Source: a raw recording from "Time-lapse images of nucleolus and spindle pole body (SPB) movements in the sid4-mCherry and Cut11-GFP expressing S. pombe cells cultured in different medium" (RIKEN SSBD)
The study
Live fission yeast (Schizosaccharomyces pombe) were grown in five media (YEA with 3% glucose, taken here as the reference; YEA with 0.04% glucose; YEA with 3% glucose and NH4Cl; EMM; EMMG) and filmed to study how nutrients affect movements in the nucleus. Each medium was imaged on a single day.

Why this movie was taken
It is one of several fields of cells in YEA, 3% glucose plus NH4Cl (dose unknown). Grey is Cut11-GFP, marking the nuclear envelope. There is no red channel, so the nucleolus and SPB have no marker of their own; cell bodies show only as faint background. Spinning-disk confocal, 512 x 512 px, 0.16 µm per pixel; 61 frames, 30 s apart, 0 to 30 min. Each frame is a maximum projection of 41 planes 0.2 µm apart, lightly smoothed, so depth is lost and envelopes can look like mottled discs rather than rings. Contrast is fixed; bleaching and drift are not corrected. Two wholly black frames are missing files, not events. No stimulus during imaging is recorded; temperature and time in the medium are unknown.

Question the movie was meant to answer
In this medium, how do the position, shape and brightness of the labelled nuclear envelopes behave over 30 min, and do nuclei in the field differ from one another?

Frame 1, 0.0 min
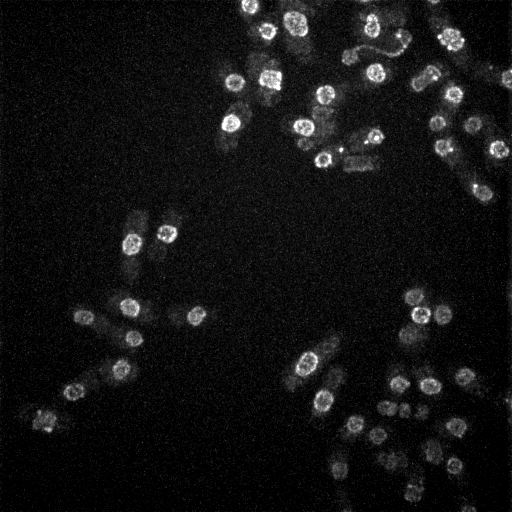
Each fission yeast cell carries one nucleus, whose double membrane is studded with nuclear pore complexes. Cut11 is a membrane-spanning nucleoporin, so Cut11-GFP outlines the envelope. In other work, Cut11 also gathers at the spindle pole bodies from prophase to mid-anaphase and helps anchor them in the membrane (PMC5981266). Mitosis is closed: the spindle lengthens inside an intact envelope, stretching it into a dumbbell before the daughters separate. In interphase, microtubules push on the envelope and keep the nucleus near the cell middle (PMC6829894). The movie asks how steady envelope position, shape and Cut11 level are in glucose medium with added ammonium; this field alone cannot show an ammonium effect.

The population is unsynchronised. Most nuclei look like interphase, compact and about 3 µm across, with mottling that probably reflects uneven pore density. One cell in the upper group is in late anaphase, its two nuclear lobes joined by a long, curved membrane bridge. An elongated nucleus nearby may be in earlier anaphase, or simply deformed. Cut11 level varies widely, and the lower-right group is mostly dimmer. Several upper nuclei carry bright spots, which could be mitotic poles or Cut11 clusters; the spots alone do not show whether a nucleus is in mitosis. One box-shaped cell shows only diffuse signal and may be unhealthy.

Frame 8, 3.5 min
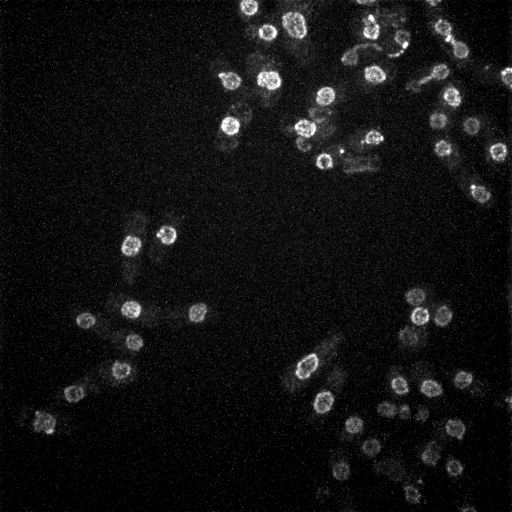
Two more cells are stretching their nuclei apart inside an intact envelope, which confirms that the elongated nucleus was in anaphase. It narrows into a dumbbell by 2 min, then its lobes draw apart on a thinning membrane bridge. A lengthening spindle probably drives this. One lobe dims, perhaps by leaving the imaged depth.

The many-spotted nucleus at the far upper right stretches from about 1 min and is now two lobes joined by a short neck, their centres about 5 µm apart. Its brightest spots do not sit at the outer tips of the lobes, where spindle poles would lie. They flank the waist and end up beside or in the neck, so they fit clusters of Cut11 in the membrane better than poles.

In the late-anaphase cell, the bridge now shows a faint gap. In other work, pore complexes are dismantled in the mid-bridge before the envelope opens there (PMC11228871); this may be that step, but severing is not established.

Most other nuclei hold shape and place. One at the left of the upper group has a pointed corner, possibly a microtubule push or pull.

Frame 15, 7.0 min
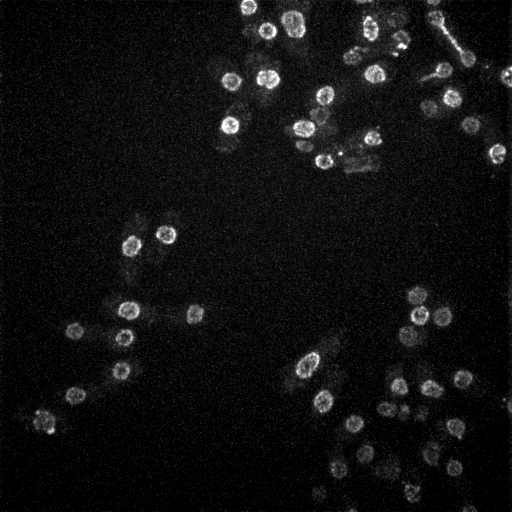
The far-right anaphase cell keeps elongating: its lobes move from about 5 to 8 µm apart, roughly 1 µm/min as projected, and the neck becomes a long, straight bridge. Spindle sliding and growth probably drive this, and the Cut11 along the bridge suggests that the envelope stays continuous around it.

In the late-anaphase cell, the gap in the bridge widens from 4 min. Only a short, faint tail is left on one lobe, and bright fragments lie beside the other. This strengthens the case for severing, with membrane probably retracting into the daughters. The third anaphase nucleus keeps its tail, while its partner fades from view by about 5 min.

The pointed nucleus rounds up, as expected if a microtubule push or pull was transient.

Two nuclei joined by one faint cell body disappear together after 6.5 min as a neighbour shifts and dims. Their cytoplasm goes with them, so the whole cell, or a joined pair, probably left the imaged depth or detached; envelope breakdown is not needed. Two nuclei in the left group also jump together between 5 and 6 min, by about 2.4 and 1.5 µm, probably as one cell moves.

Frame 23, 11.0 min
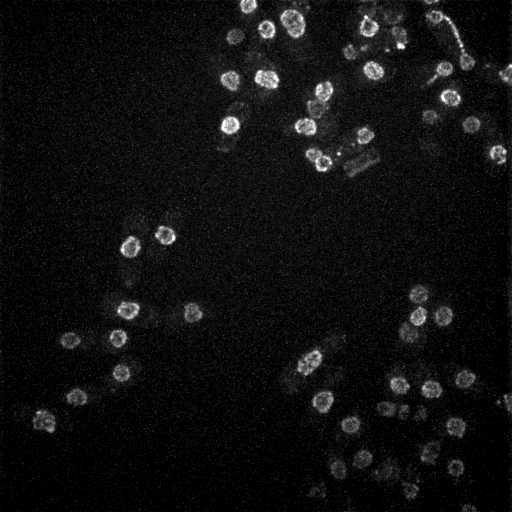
The spindle in the far-right anaphase cell is probably reaching the limits of the cell. Its nuclear lobes separate only from about 8 to 9 µm, far slower than before, and the straight bridge bows into an arc. A spindle that keeps growing after the lobes are blocked near the cell tips would buckle this way, though cell tilt or slackening membrane could contribute. Cut11 is beaded along the bridge, but the bridge remains connected.

In the cell whose bridge broke, the bright fragments dwindle, leaving one prominent spot beside a lobe; membrane clearance or reabsorption would explain this. The tailed anaphase nucleus keeps its tail, slightly shortened.

Two large interphase-like nuclei deform and recover. The largest upper nucleus draws out a Cut11-bright point at 9-10 min and is a smooth oval again by 11 min. The elongated nucleus at the edge of the lower-right group tapers along its cell, from about 4.9 to 5.7 µm long at 10 min, and is nearly back by 11 min. Such quick recovery suits a passing force on an elastic envelope, probably from microtubules, rather than division.

Between 7.0 and 7.5 min a dim nucleus jumps nearly 2 µm against its neighbour just as the box-shaped cell tilts, so cells probably shifted together. The dim nucleus that appears in the upper group probably entered the imaged depth. Most other envelopes remain compact.

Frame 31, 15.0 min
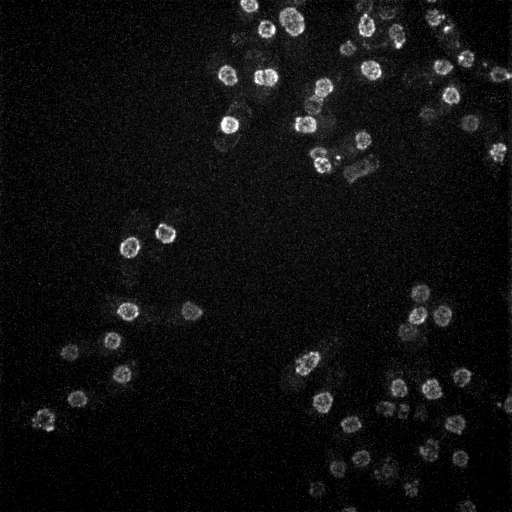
The far-right anaphase cell is now separating its daughter nuclei. Its Cut11-labelled bridge stays continuous to about 13 min, breaks into beads with a gap by 13.5 min, and is reduced to scattered bright fragments by 14.5-15 min. Both lobes round up and, as projected, ease back from about 9 to 8.4 µm apart, as though tension or compression from the spindle has gone. Local envelope opening and spindle disassembly probably underlie this, but Cut11 loss alone cannot separate severing from pore-complex removal. The tailed nucleus loses its tail too, leaving a small spot by 13 min, so three cells have now passed through the same sequence.

A large, many-spotted nucleus cut by the field edge moves into view as a smaller, dimmer ring with one bright spot on its outer side. Early anaphase could explain this, but no partner or bridge is visible yet.

The largest upper nucleus stays a single oval. Another upper nucleus looks sharply two-lobed but does not lengthen, better fitting overlapping nuclei or deformation than anaphase.

In the left group, one dim nucleus drifts about 2 µm over 4 min and fades further, while the other nucleus of the pair that jumped together drifts about 1 µm. Slow turning and tilting of one cell would explain both.

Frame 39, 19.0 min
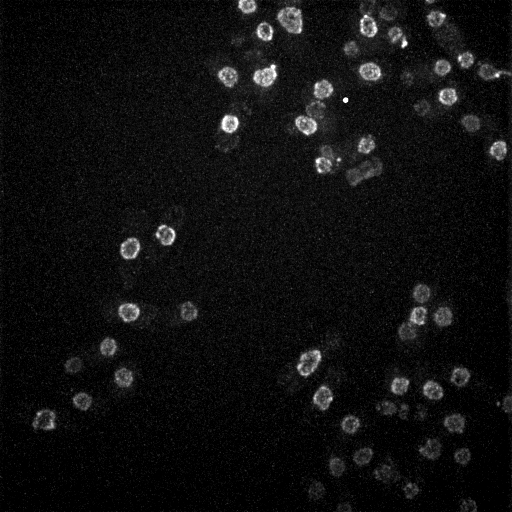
A fourth cell is now in anaphase at the right edge of the upper group. At 15 min its envelope carried only a bright spot on one side. The nucleus then moves about 2 µm inward over 4 min, trailing a thin, Cut11-bright bridge that runs out of view and is visible from about 16 min. An elongating spindle is the likeliest cause, although the sister lobe lies outside the field. The bright spot stays near the base of the bridge, so this Cut11 cluster was present before any bridge break-up.

In the far-right daughters, the last bridge fragments disappear while both nuclei stay compact, consistent with membrane clearance or reabsorption. Beside the nucleus that lost its tail, a dim envelope emerges about 6 µm away from about 16 min, where its partner had faded; this is probably the sister returning to the imaged depth.

One daughter of the first dividing cell looks smaller and rounder, with the Cut11-bright spot left beside it after its bridge broke now slightly apart from the envelope.

The two-lobed nucleus becomes one oval, then grows a bright bud by 19 min; it fits deformation better than two overlapping nuclei. The largest nucleus becomes angular again. Microtubule forces probably contribute to both.

In the left group, a dim nucleus drifts steadily another 2 µm, while most envelopes hold position.

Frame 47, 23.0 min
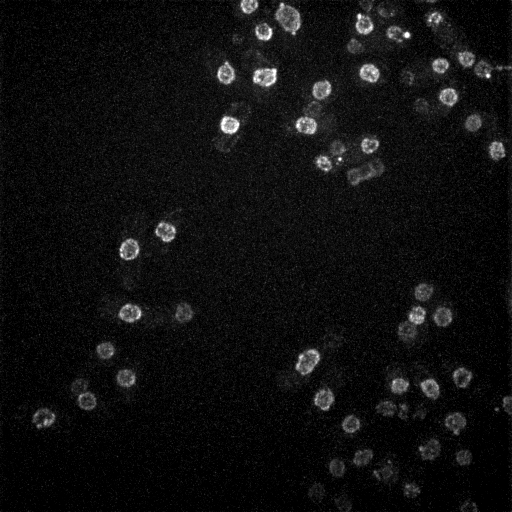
The anaphase cell at the right edge is probably near the end of spindle elongation. Its visible nucleus moves only about 1 µm inward, against 2 µm before, and nearly stops after 21 min, while the thin Cut11 bridge becomes faint and beaded. The persistent bright spot now sits on the envelope to one side of the bridge, so it is a separate Cut11 cluster rather than the bridge's own base. This resembles the stage before the other bridges broke up, but the sister is still out of view and severing is not shown.

Elsewhere, envelopes sprout and lose points. The upper nucleus's bud lengthens slightly by 19.5 min, is gone by 20.5 min, and leaves an oval that later turns angular, so it was a brief deformation. The largest nucleus grows one bright tip at about 21 min and a second at the opposite end by 22.5 min, and two others have a single tip or bud. Microtubule forces on the envelope, perhaps through the SPB, could do this; early mitosis in the largest nucleus is less likely, but open.

The daughter of the first dividing cell keeps its bright Cut11 spot close beside it. In the left group, a dim nucleus fades and shifts about 3.5 µm to lie beside a brighter one, probably by whole-cell movement and tilt.

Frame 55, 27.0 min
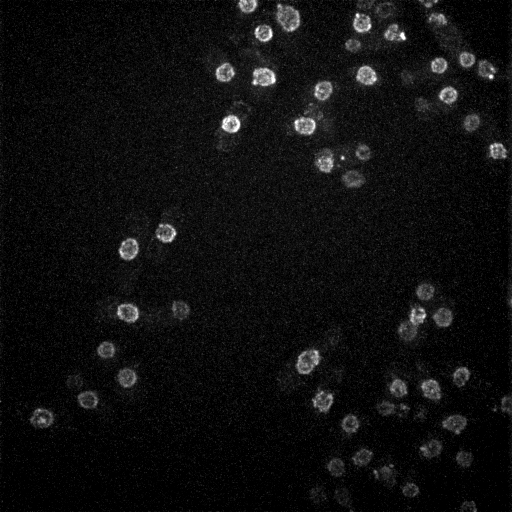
The fourth anaphase cell, at the right edge, has now lost its visible Cut11-labelled bridge. The beaded strand persists to about 25 min, shrinks to a spot or two by 25.5-26.5 min and is gone by 27 min, while the nucleus stays compact and keeps its bright spot. As the bridge goes, the nucleus eases back outward by about 0.5 µm, as though spindle push has gone. This repeats the sequence in the other three cells and supports late anaphase. Bridge opening and spindle disassembly probably underlie it, though the sister remains unseen.

The box-shaped cell holds its outline until 25.5 min, then appears as a short oval by 26.5 min. It probably tipped toward end-on, because neighbouring nuclei jump at the same time: a dim one moves about 2 µm onto a brighter one, and another shifts and dims. Whole cells probably moved here, not nuclei within them.

The largest nucleus keeps both tips through 26 min, the lower one barely visible by 27 min, and does not lengthen; another loses its single tip by 24.5 min. This favours force on the envelope over early mitosis, and on the largest nucleus that force or the resulting shape lasts for minutes. The bright spot beside the first cell's daughter now abuts its envelope, supporting a membrane-associated Cut11 cluster.

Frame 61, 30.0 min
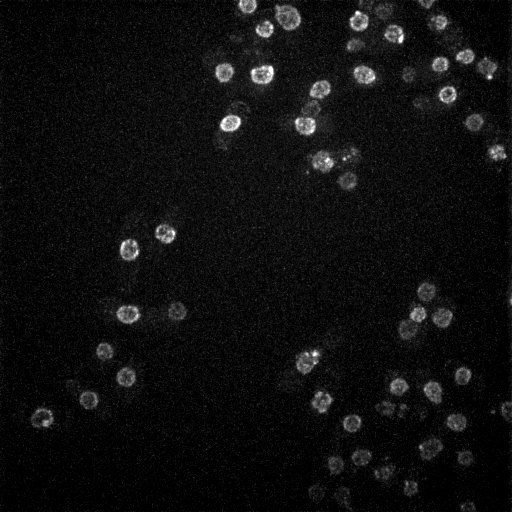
The population ends the movie mostly in interphase, with no new anaphase and no bridge re-forming in the cells that divided. Most nuclei in the left and lower-right groups hold position, and the dim-to-bright differences persist. The largest nucleus still shows small opposite tips at 27.5-29 min and ends blunter, without having lengthened, which argues further against mitosis there.

At the bottom of the upper group, three neighbouring profiles change together between 28 and 29.5 min. A dim ring becomes patchy, the end-on box-shaped cell becomes rounder, and the bright nucleus with a dim one lying over it becomes one broad, spotted profile. Shifting or tilting cells would probably do this; envelope breakdown is less likely, because fission yeast mitosis is closed.

The elongated nucleus at the edge of the lower-right group gathers a bright Cut11 focus at one end by 29-29.5 min, then shows several spots by 30 min. Cut11 gathering at the SPB before mitosis is possible, but without an SPB marker or elongation, a pore cluster or membrane bud remains open.

The first cell's daughter with the neighbouring bright spot is rounder, and the spot now lies along its envelope, supporting an envelope-associated Cut11 cluster.

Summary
Fission yeast divide the nucleus inside an intact envelope, and Cut11-GFP, a pore-complex nucleoporin, let us follow that envelope in an unsynchronised population. Most nuclei stayed compact and near their starting place, as expected in interphase, while four cells were seen in anaphase. One already had a long, curved bridge at 0 min, which broke up by 7 min. An elongated nucleus became a dumbbell by 2 min, and its tail was gone by 13 min; its partner faded from view by 5 min and probably reappeared from 16 min. The far-right nucleus stretched from about 1 min. Its lobes reached about 8 µm apart by 7 min and 9 µm by 11 min, then its bridge beaded and fragmented at 13.5-15 min. A fourth, at the field edge, showed a bridge from about 16 min and lost it between 23 and 27 min, with its sister out of view. Spindle elongation probably drove the stretching, and local envelope opening the bridge loss, though neither spindle nor opening was seen directly. Some other envelopes grew points or buds, and larger jumps probably came from whole cells moving.

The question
The movie answers this partly. Nuclei clearly differ. At 7 min, bridged anaphase nuclei sit among compact ones, and by 15 and 30 min the visible daughters are compact. Shape also changes outside division: the largest nucleus has opposite tips at 23 min and is blunter at 30 min. Position is mostly stable, but some nuclei are displaced. In the left group, two nuclei jump together at 5-6 min and one then fades as it drifts, which points to a moving, tilting cell, though nuclear movement cannot be excluded without clear cell outlines. Brightness differs persistently, with the lower-right group mostly dimmer at 0 and 30 min. Even steady nuclei lose roughly a quarter of their signal, as bleaching would cause, so with imaged depth also varying, change over time cannot be read as change in Cut11 amount. One field cannot show an ammonium effect; the same bridge bowing, beading and loss also occur in another ammonium field and in a reference field, so the sequence is not special to ammonium.

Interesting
1. Bright Cut11 clusters seem to be shared unequally between daughters. One daughter of the first cell keeps a bright spot from 7 to 30 min, while its apparent sister stays dimmer without one. The edge nucleus keeps a spot that was there before its bridge broke, and spots on the far-right nucleus moved to its neck. Similar clusters, present before the bridge forms and kept beside one daughter, appear in another ammonium field. Unequal inheritance of a pre-existing pore cluster is therefore at least as likely as leftover bridge membrane. Confidence is moderate for the spots, low for the cause. Test with a membrane marker, a second nucleoporin and many tracked sister pairs.

2. The far-right bridge bowed around 11 min, and its daughters eased back from about 9 to 8.4 µm after it broke; the edge nucleus also eased back about 0.5 µm. A spindle compressed against the cell ends could explain both. Confidence is moderate to low because tilt shortens projected distances, though bowing before break-up recurs in the other fields. Test with labelled tubulin, 3D tracking and laser cutting.

3. Points and buds formed on non-dividing envelopes. Some lasted 1-2 min, but tips on the largest nucleus lasted about 6-8 min. In other work, microtubules deform an elastic envelope, most strongly near the SPB (PMC6829894), which would suit the brief ones; the lasting tips need a steadier force or a local membrane change. Confidence is moderate for the shapes, low for the cause. Test with SPB and microtubule markers and microtubule depolymerisation.

